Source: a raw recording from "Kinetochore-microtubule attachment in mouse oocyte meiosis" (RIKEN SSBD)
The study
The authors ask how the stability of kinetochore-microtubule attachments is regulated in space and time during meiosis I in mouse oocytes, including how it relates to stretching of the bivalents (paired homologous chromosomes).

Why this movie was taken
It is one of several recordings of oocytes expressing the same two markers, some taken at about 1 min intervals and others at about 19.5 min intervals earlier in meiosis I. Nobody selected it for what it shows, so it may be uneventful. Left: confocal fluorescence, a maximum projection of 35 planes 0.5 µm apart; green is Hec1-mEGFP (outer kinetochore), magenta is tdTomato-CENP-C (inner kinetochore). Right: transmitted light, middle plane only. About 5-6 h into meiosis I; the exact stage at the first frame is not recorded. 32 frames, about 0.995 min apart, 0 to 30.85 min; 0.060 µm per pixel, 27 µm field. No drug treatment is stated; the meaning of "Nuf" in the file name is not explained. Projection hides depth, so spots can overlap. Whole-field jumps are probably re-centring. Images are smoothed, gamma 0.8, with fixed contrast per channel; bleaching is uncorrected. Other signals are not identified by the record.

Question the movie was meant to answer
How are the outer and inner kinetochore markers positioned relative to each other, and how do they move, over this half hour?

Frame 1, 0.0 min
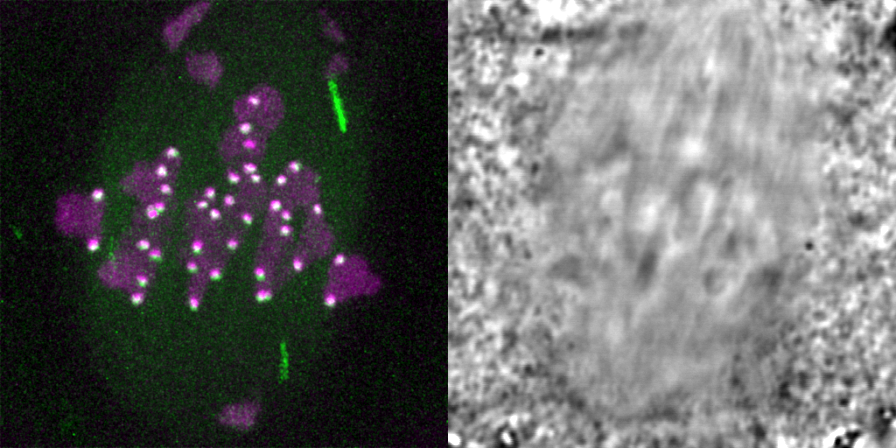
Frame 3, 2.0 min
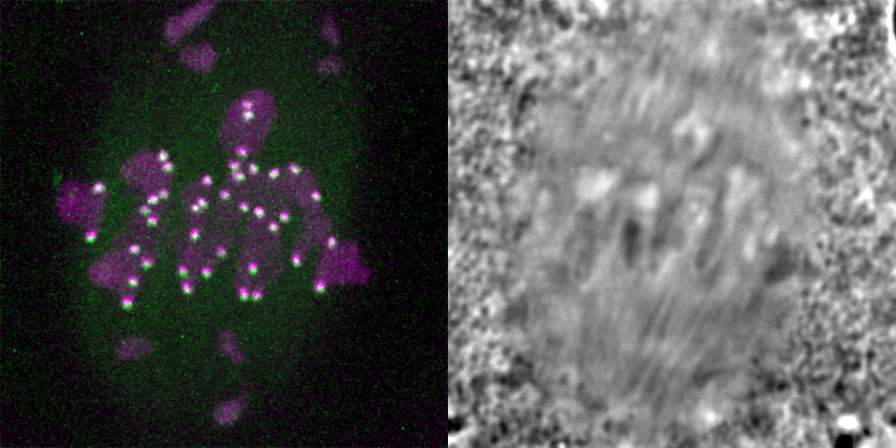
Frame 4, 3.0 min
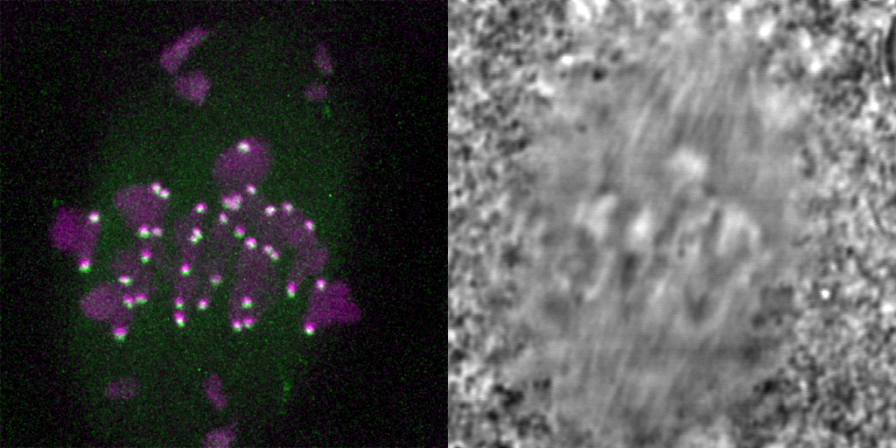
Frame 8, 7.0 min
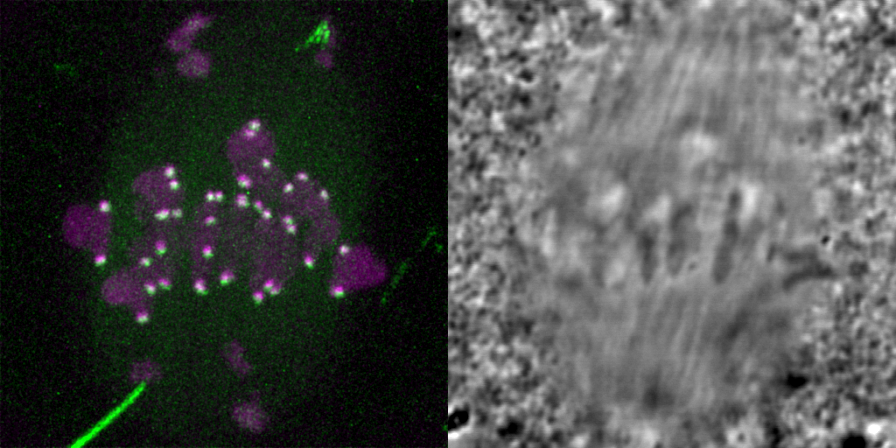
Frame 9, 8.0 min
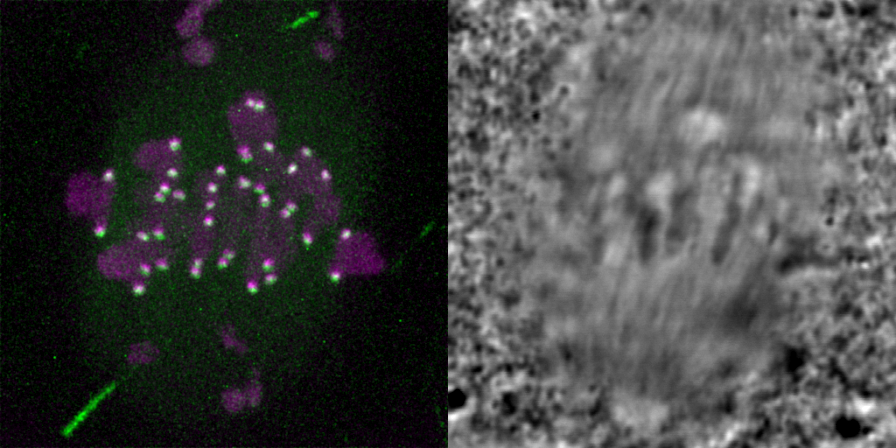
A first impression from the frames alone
Off-band bivalent reaches the level of its poleward neighbour and stays there, through oscillations. The off-band chromatin starts clearly farther toward its pole than the neighbouring poleward mass, by roughly 3-4 µm by eye. By about 20.9 min the two are nearly level, and they stay within about 1 µm of each other. This comparison does not use the edge-bivalent row, whose own drift complicated the earlier measurement. The notes show that the likely kinetochore pair keeps about 3 µm spacing while reversing several times. Established: congression can proceed by biased oscillation. Inference: a bivalent already stretched, so probably bi-oriented, is still congressing late. Part of the convergence may come from the neighbour moving poleward or from tilt in depth.

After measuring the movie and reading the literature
Late chromosome pair drifts in, already pulled taut
In a maturing mouse egg, one chromosome pair that sat off the main row moved about 2 µm towards it over half an hour, with its two ends apparently already pulled towards opposite poles, which looks like ordinary late alignment, although a flat projection cannot rule out tilting of the whole spindle.

The test that would decide this, 3D tracking, cannot be run on a projection. The nearest 2D substitute came out partly against congression: a mode fitted to seven other kinetochores takes up over half of the approach, leaving 0.9 of 2.1 µm.

In this oocyte one chromatin column starts above the chromosome band, farther toward its pole than the mass beside it. The straight distance between their outermost kinetochores falls from 5.75 to 3.77 µm, which in-plane rotation and re-centring cannot produce. In image coordinates the vertical gap closes from about 3.1 to 0.3 µm by 20.9 min and stays within 1 µm. But three edge bivalents turn about 10° in plane, and along their axis the gap goes from 3.4 to 1.1 µm: an approach, not full levelling.

Mostly the off-band body moved: 1.5-2.1 µm inward, against 0.25-0.9 µm outward for the neighbour. There is one clear outward reversal, not several, partly shared with the neighbour.

The column's upper and lower kinetochores keep 3.04 ± 0.21 µm spacing in 28 of 32 frames. Hec1 is displaced toward opposite poles at the two ends, as in 3 of 3 edge bivalents. That supports a bi-oriented, stretched bivalent. However, a third kinetochore moves separately, and the lower one is ambiguous in frames 4-7, so the pairing is inferred.

Inward movement occurs in both comparable movies: two pairs in L26 (13.7 to 9.7 and 12.4 to 9.1 µm) and one body in L13 (6.4 to 3.6 µm). That makes four chosen bodies in 3 of 3 oocytes, with selection bias possible. Constant spacing does not repeat: both L26 pairs lengthen.

I put ordinary late congression at about 0.7 and tilt as the main cause at about 0.25. The projection could have produced part or all of the shift. Motors, forces and attachments are untested.

The source paper was not found; only its abstract was read. PMC12457643 already states that homologue pairs are stretched as the spindle elongates and that stretched chromosomes then align; PMC3816256 describes bi-orientation on the plate followed by low-amplitude oscillation. What is left is a single fixed-spacing trace. The finding is probably ordinary, and interest is low.

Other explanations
1. Spindle tilt in depth as sole or main cause: about 0.25. For: the shared mode, plate narrowing, opposite drift of L2 and R; a 15° tilt at 7 µm depth would give about 1.8 µm (my arithmetic). Against: 0.9 µm remains after removing the shared mode; edge-bivalent projected lengths change little (L1 3.06 to 3.13, L2 3.25 to 3.05, R 2.72 to 2.85 µm), but that is insensitive to small tilts; OB and N look alike in transmitted light, weak because relief shading runs the same way. Not excluded.
2. Neighbour moving poleward as main cause: about 0.03. N moved 0.25-0.9 µm, OB 1.5-2.1 µm.
3. In-plane rotation or re-centring only: under 0.02. The in-plane distance still falls 2 µm. Rotation does account for about 0.6-0.8 µm of the vertical levelling.
4. Wrong pairing of O1 and O3 among at least two overlapping bivalents: about 0.1, not exclusive of the others. It would remove the constant-stretch claim, not the movement.

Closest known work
Nearest: PMC12457643 (Kif11 haploinsufficiency, mouse oocytes; opened, passages read). Same: states that spindle elongation stretches homologue pairs and that stretched chromosomes then align at the equator; cites region-dependent oscillation. Differs: about KIF11 dosage; no fixed-spacing trace of a late off-band bivalent in the passages read.
PMC3816256 (Sgol2, mouse oocytes; opened, passages read). Same: chromosomes invade the elongating spindle, bi-orient on a plate, then oscillate at low amplitude. Differs: 5-10 min intervals, no single late bivalent at 1 min in the passages read.
Kitajima et al. 2011 and Takenouchi et al. 2024: seen only as cited in these; not opened. PMC4742958 (NuSAP and Kid, vertebrate cells): search abstract only.
Left as new: at most the 1-min trace of one late bivalent at constant projected spacing.

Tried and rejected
- Spindle axis from the green ellipse: clipped by the field in most frames; edge-bivalent axis used.
- First tracking of L1 and Rb failed; redone by offset. L1 remains unreliable in frames 3, 4 and 6.
- Two-row plate midpoint: too noisy.
- Two-Gaussian row fit as tilt proxy: narrowing fits compaction or less tilt.
- Transmitted-light depth cue: not decisive.
- Automatic linking of all kinetochores: only 3 of 38 tracks lasted in the main movie, none off-band, and it crashed on L13; not used.
- Ranked outermost kinetochores in L13 showed no clear trend because the axis estimate wandered (45-67°); replaced by 10-frame identity tracking at three fixed axes, which found movement.
- Shared-mode removal: partly against my reading; it cannot tell tilt from real co-movement.

